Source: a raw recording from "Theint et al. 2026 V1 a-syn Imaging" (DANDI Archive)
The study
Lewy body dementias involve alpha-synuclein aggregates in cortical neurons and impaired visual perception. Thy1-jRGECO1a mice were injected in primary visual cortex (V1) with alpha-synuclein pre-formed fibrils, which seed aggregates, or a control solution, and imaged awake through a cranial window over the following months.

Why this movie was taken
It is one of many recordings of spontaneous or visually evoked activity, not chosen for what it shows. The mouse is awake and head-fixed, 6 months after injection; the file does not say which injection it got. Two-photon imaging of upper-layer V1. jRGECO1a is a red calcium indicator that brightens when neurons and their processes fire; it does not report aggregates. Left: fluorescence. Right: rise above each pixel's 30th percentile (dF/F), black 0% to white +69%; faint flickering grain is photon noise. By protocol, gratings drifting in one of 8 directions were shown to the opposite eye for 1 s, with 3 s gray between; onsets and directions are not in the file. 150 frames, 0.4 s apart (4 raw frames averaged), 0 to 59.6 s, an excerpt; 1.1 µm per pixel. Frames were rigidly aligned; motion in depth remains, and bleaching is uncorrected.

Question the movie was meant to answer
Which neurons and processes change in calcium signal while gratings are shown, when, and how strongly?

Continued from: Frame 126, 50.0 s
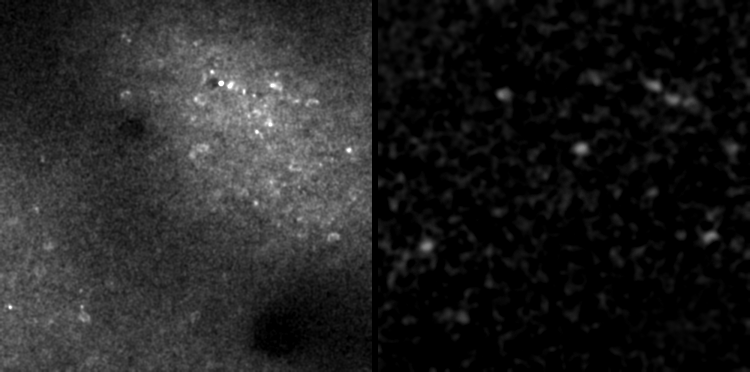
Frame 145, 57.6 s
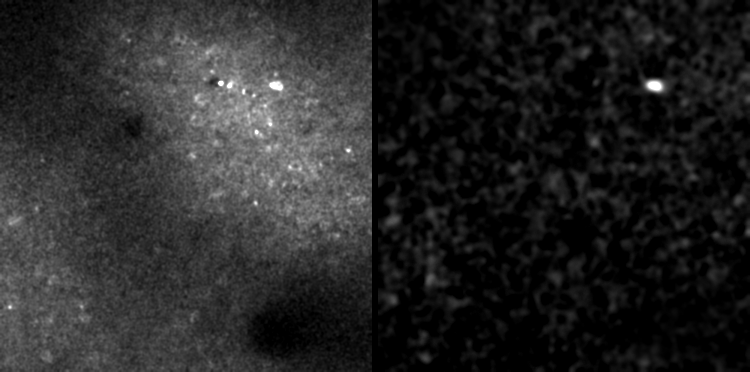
Firing passes through single probable neurons and ends in one of the strongest calcium rises of the clip. The ring-shaped soma near the lowermost puncta, active at 47.2 s, builds from a weak signal at 50.0 s to a very strong one at 51.2 s, then stays about half as strong through 52.4 s and is gone by 53.2 s, so it probably kept firing for some 2 s. A soma at the lateral edge rises with it but is lost by 52.4 s.

The whole field dips to about 13% below its typical level at 53.6 s and stays subdued at 55.2 s. The rings stay sharp and the steady puncta keep their brightness, so diffuse calcium activity in axons and dendrites has probably fallen; a small border site still rises against this lull. A soma on that border, active at 50.0 s, returns at 56.4 s and fades.

At 57.2 and 57.6 s a small soma or thick process lateral to the puncta row is intensely raised, after a strong rise at 49.2 s and a weaker one at 54.8 to 55.2 s. The neighbouring puncta hold position and brightness, so a vigorous burst fits better than refocusing. Whether a grating drove it is unknown.

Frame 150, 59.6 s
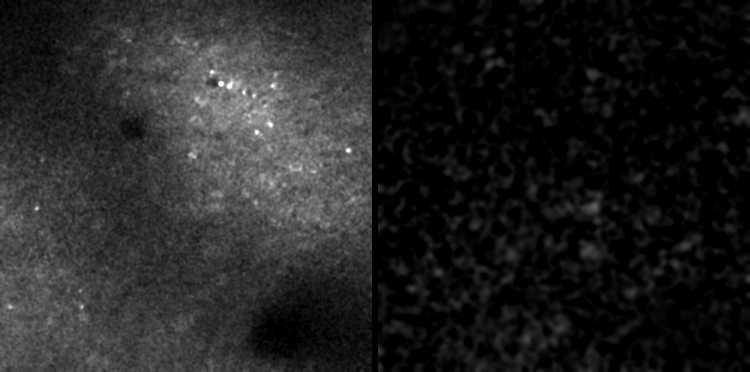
The vigorous burst ends, and calcium is cleared from the small soma or thick process beside the puncta row. Its rise above its surroundings falls by a third by 58.0 s, then roughly halves by 58.4 s and is at baseline by 58.8 s. The puncta row stays in place, so extrusion and buffering fit this graded decay better than refocusing. The fall is slower than the 0.11 to 0.18 s half-decay reported for such mice (PMC6181368), so a few further spikes or slow clearance after a large calcium load probably prolonged it. The neuropil sinks to about 8% below its typical level by 58.8 s with the steady puncta unchanged, a further lull in diffuse activity. A weaker site in the neuropil below the row stays raised from 57.6 to 58.8 s despite that lull, perhaps through low-rate firing.

At 59.2 s two sites, one on the row and one just lateral to it, rise and are nearly gone by 59.6 s. Only the area beside the row's second punctum swells while the rest of the row stays still, as at 14.4 and 26.0 s, so a source next to it has probably fired briefly again. By 59.6 s only weak patches remain near the lower border and in the dim tissue. The excerpt ends with sparse activity, and nothing ties these last responses to a grating.

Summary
Excitatory neurons in this awake mouse's upper V1 fire brief bursts. Calcium enters through voltage-gated channels, jRGECO1a brightens, and extrusion and buffering return it toward baseline; in such mice the signal halves in 0.11–0.18 s (PMC6181368), so a cell can switch on and off between 0.4 s frames. Over the minute, small, changing sets of probable neurons took turns. Three were strong at 9.2 s and all active sites were quiet by 11.2 s; a single soma stood out at 15.2 s. One cell at the bright neuropil's lower border was active at 9.2 s, repeatedly from 17.6 to 30.0 s with a lull around 24 s, and briefly again at 38.8 and 48.4–48.8 s. A source among the lower puncta fired for long spells at 22.4–24.0 and 38.8–41.2 s. Groups followed at 26.0, 40.4 and 47.6–49.2 s, and a small soma or thick process rose strongly at 57.2–57.6 s. Beneath this, the neuropil swung together by about 10% up and down, with lulls at 11.2, 13.6, 26.4–27.2, 42.0–43.6 and 53.6 s. Steady puncta kept their brightness through the lulls (102–107% of their median while tissue fell to 89%), so these are probably synchronous calcium changes, not laser, detector or focus changes. Movement clearly spoils 23.6 s and may alter single sites at 22.0, 29.6, 39.2 and 49.6 s.

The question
The movie answers this partly. It shows which sites and how much of the neuropil changed, and when. The best-supported rises are the soma-sized sites at 9.2 and 26.0 s, the border cell at 17.6–22.0 s, the ring-shaped somata at 31.2–34.0 and 46.8–51.2 s, and the site at 57.6 s, because nearby puncta held or outlines stayed visible as signals changed. Several reached the top of the 69% scale, so they cannot be ranked; most were weaker. Neuropil moved between roughly -14% and +12% of its typical level. A process was clear only at 38.4 s. The diffuse signal carries a weak component repeating every 4.0 s, the grating cycle, about a tenth of its variance (p about 0.04 against matched noise). Three other grating recordings share it and two spontaneous ones, including one of this mouse, do not, so part of the neuropil signal is probably visually evoked. Onset times and directions remain unknown, so no single cell's response can be called evoked or tuned, and one recording of unknown treatment cannot show an alpha-synuclein effect.

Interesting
1. The border cell stayed active for over 4 s and kept returning, outlasting a single grating, and it fired together with the same neighbour at 9.2, 18.0 and 48.4 s. This could reflect spontaneous bursting, arousal, shared input or raised excitability. I am fairly confident of the repeated activity but not of its cause. Aligning it to stimulus, running and pupil records, with cell-attached recording, would test this.

2. The neuropil rises and falls as one sheet across 400 µm, only partly in step with the 4 s stimulus cycle. In other V1 work neuropil is coherent over at least 200 µm and answers gratings more reliably than somata do (PMC5519560). Brain state, movement and vision could all drive it here; I am fairly confident it is calcium. The puncta that serve as the reference are probably indicator stored in lysosomes (PMC4846379), though lipofuscin is possible. Locomotion and pupil records, and a calcium-insensitive second channel, would separate these causes.

3. A straight process about 125 µm long is raised at 38.4 s, linking two sites that were both active at 8.8 s. It could be a dendrite or axon filled by spikes, or pass two cells by chance. The line stands out well above its flanks and the steady puncta held, but it is one frame, so my confidence is moderate to low. Faster volumetric imaging with a structural marker could trace its parent soma and the spread of calcium.

